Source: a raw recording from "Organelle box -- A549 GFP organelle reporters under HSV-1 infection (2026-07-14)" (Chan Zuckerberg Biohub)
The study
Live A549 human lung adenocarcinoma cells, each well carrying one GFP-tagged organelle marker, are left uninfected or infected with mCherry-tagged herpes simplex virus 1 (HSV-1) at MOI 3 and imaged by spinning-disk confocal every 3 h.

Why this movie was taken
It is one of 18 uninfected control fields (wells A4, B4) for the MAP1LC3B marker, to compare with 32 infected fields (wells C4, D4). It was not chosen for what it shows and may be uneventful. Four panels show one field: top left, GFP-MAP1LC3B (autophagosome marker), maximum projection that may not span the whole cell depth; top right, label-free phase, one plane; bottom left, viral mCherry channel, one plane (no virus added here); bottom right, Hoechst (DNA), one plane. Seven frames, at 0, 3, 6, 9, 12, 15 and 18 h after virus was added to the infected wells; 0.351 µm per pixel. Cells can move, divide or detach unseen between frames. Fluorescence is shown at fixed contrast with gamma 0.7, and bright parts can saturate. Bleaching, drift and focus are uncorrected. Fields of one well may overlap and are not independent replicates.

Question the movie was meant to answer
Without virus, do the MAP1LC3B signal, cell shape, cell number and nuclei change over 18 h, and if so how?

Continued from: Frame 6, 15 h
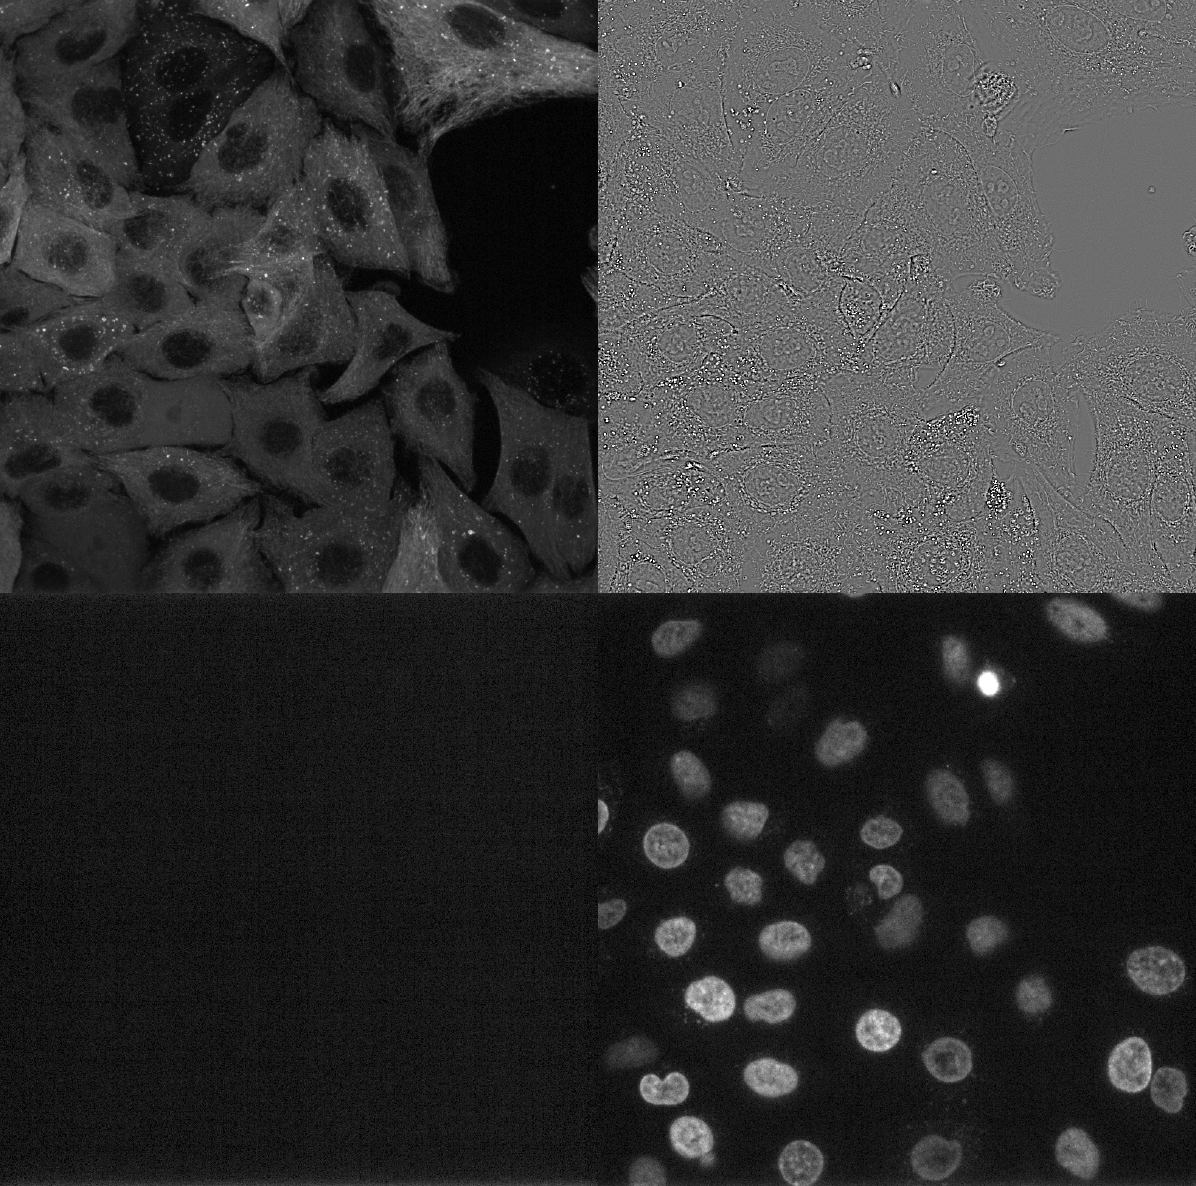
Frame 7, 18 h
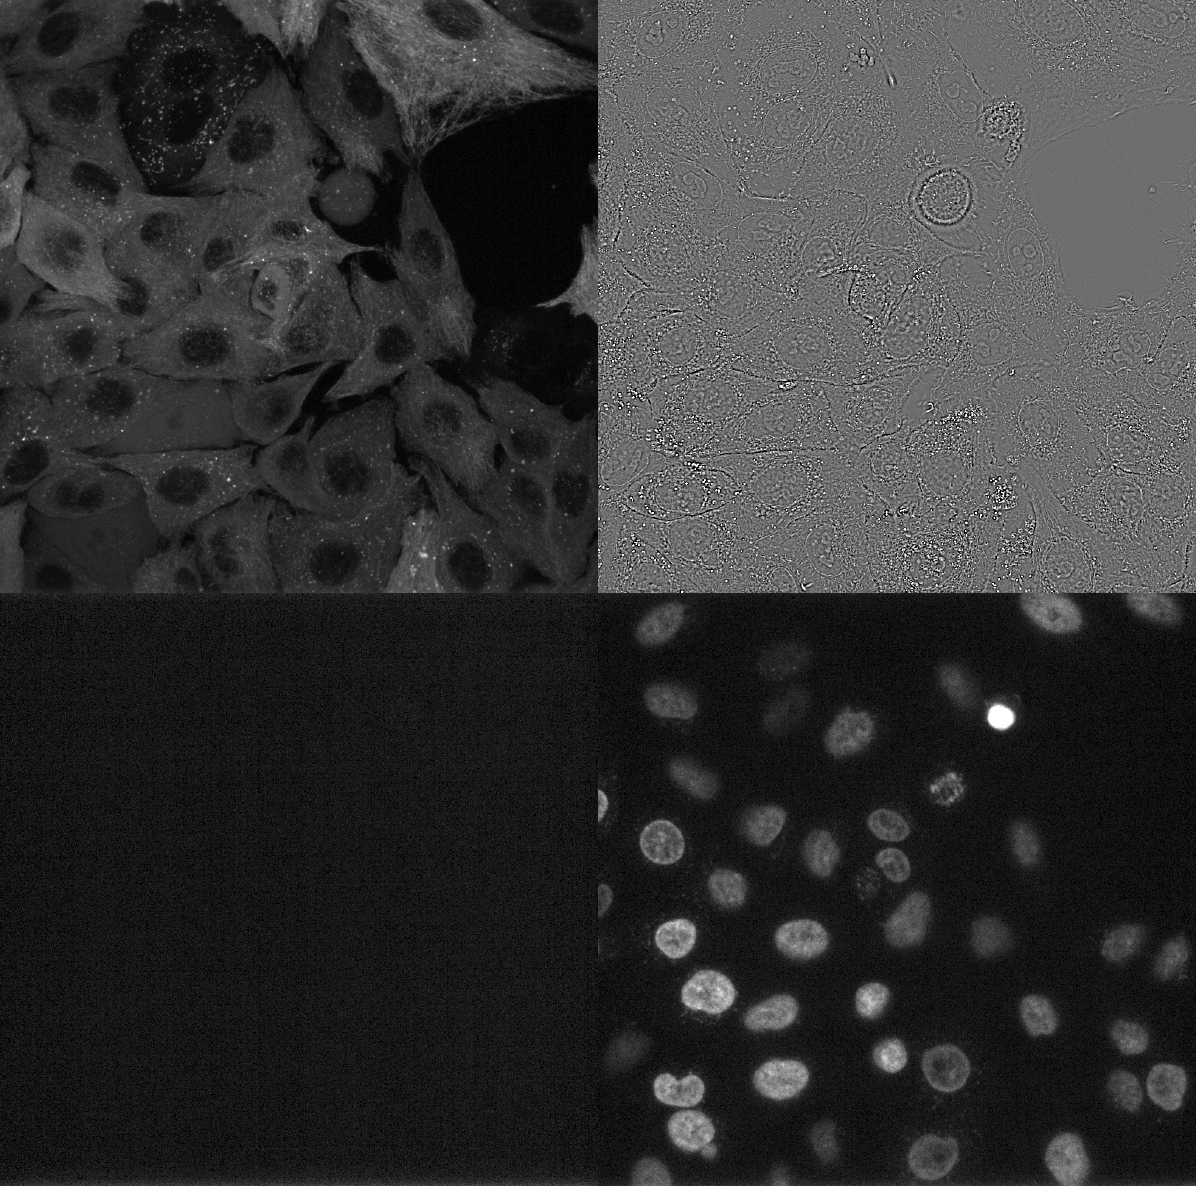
Cell division continues, so the uninfected field ends more crowded than it began. Below the central cluster, at the gap's lower margin, beside it to the right, and probably at the bottom edge, single interphase nuclei have been replaced by close pairs of smaller ones, indicating up to four more unseen divisions.

Another cell beside the gap has rounded up and condensed its chromatin into an irregular, clumpy mass without an aligned plate. This fits prometaphase better than death, though without a later frame early apoptosis stays possible. Its many MAP1LC3B puncta have given way to diffuse signal, as in the 9 h metaphase cell, although the projection may miss part of its height.

The binucleate cell stays rich in puncta, while most others keep a few, so basal autophagy varies between cells without population-wide build-up. The central body's neighbour now has a smooth oval nucleus, weakening my indentation evidence for enclosure. The condensed remnant persists; mCherry stays blank.

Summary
These A549 cells run basal autophagy while they crawl, spread and divide. In most of them GFP-MAP1LC3B is mainly diffuse, with puncta that probably mark autophagosomes, and the number of puncta reflects formation minus clearance. From 0 to 6 h, cells mainly reshaped and migrated into gaps, while bright puncta per cell area fell by about 40–50%; they then stayed near that level or drifted slightly lower. At 9 h one cell stood in metaphase, and by 12 h its two daughters had flattened with re-formed nuclei. Several other divisions were inferred from new pairs of small nuclei at 12, 15 and 18 h. At 18 h a rounded cell with clumped chromatin was probably in prometaphase. The internal gaps largely closed, but the large open area only shrank. Cells differed: one probably binucleate cell stayed rich in puncta, a few kept fibrous signal, and two kept smooth signal that also filled the nucleus. Death was limited: a condensed remnant persisted beside its host and then one of the host's daughters, and a small central cell rounded but kept its GFP. Viral mCherry stayed blank.

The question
The movie answers partly. Counting edge-cut and dim nuclei, about 36 were present at 0–6 h, 35 at 9 h, 40 at 12 h, 41 at 15 h and 44 at 18 h, so growth came after 9 h; migration across the field edge could contribute. Cell cover rose from about 55% to 81% through spreading, then division, with rounding of the likely mitotic cells at 9 and 18 h. Most nuclei stayed round or oval in interphase, and new pairs began smaller. MAP1LC3B showed no accumulation: bright puncta per cell area fell early and then roughly levelled, while the diffuse signal fell only about 11% over 18 h. Two other uninfected fields, one from each control well, showed a similar early fall, one of them already nearly confluent, so spreading alone does not explain it. Near-constant punctum width argues against focus as the main cause; bleaching could add a little, and settling after handling is a guess. An infected field should therefore be compared at matched times, not with its own 0 h. Three fields cannot represent all controls, and puncta alone cannot measure flux.

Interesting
1. The puncta-rich cell showed one nuclear shadow at 0 and 3 h and two from 6 h. Its diffuse GFP halved by 18 h while its puncta did not decline. Failed cytokinesis and movement of soluble LC3 onto membranes are possible (binucleate: moderately sure; cause: unsure), but thinning as it spread could also lower the diffuse signal. Its weak Hoechst may reflect dye efflux, since about 1% of A549 cells formed a dye-excluding, ABC-transporter-sensitive side population in one study (PMC5354815). Membrane-labelled frequent imaging, bafilomycin, lipidation-defective LC3 and an ABCG2 inhibitor would test these ideas.

2. The rounded 18 h cell lost the many puncta it had at 15 h, and the 9 h metaphase cell had few. In other cells autophagosome synthesis is repressed at mitotic entry (PMC7138195), which would fit, but the metaphase cell already had few at 6 h and rounding may hide puncta (low confidence). LC3 puncta can outlast the start of mitosis, so minute-scale imaging of ATG13 or WIPI2 would test formation better.

3. Two cells kept smooth GFP filling nucleus and cytoplasm equally for 18 h, with few puncta, while nuclei elsewhere stayed dark. Free GFP behaves this way, but a lipidation-blocked LC3 also enters nuclei (PMC2843706), so a cleaved reporter or poor lipidation is possible (pattern: sure; cause: unsure). Bafilomycin and antibody to endogenous LC3 and GFP would separate them.

4. The small central cell kept speckled DNA from 6 to 18 h, with puncta over it late and GFP-filled cytoplasm throughout. It could be an entotic cell attracting LC3, as engulfment can cause elsewhere (PMC5813257), or simply a crowded, overlapped cell (low confidence). Confocal stacks with membrane and LAMP1 markers, and ROCK inhibition, would distinguish these.

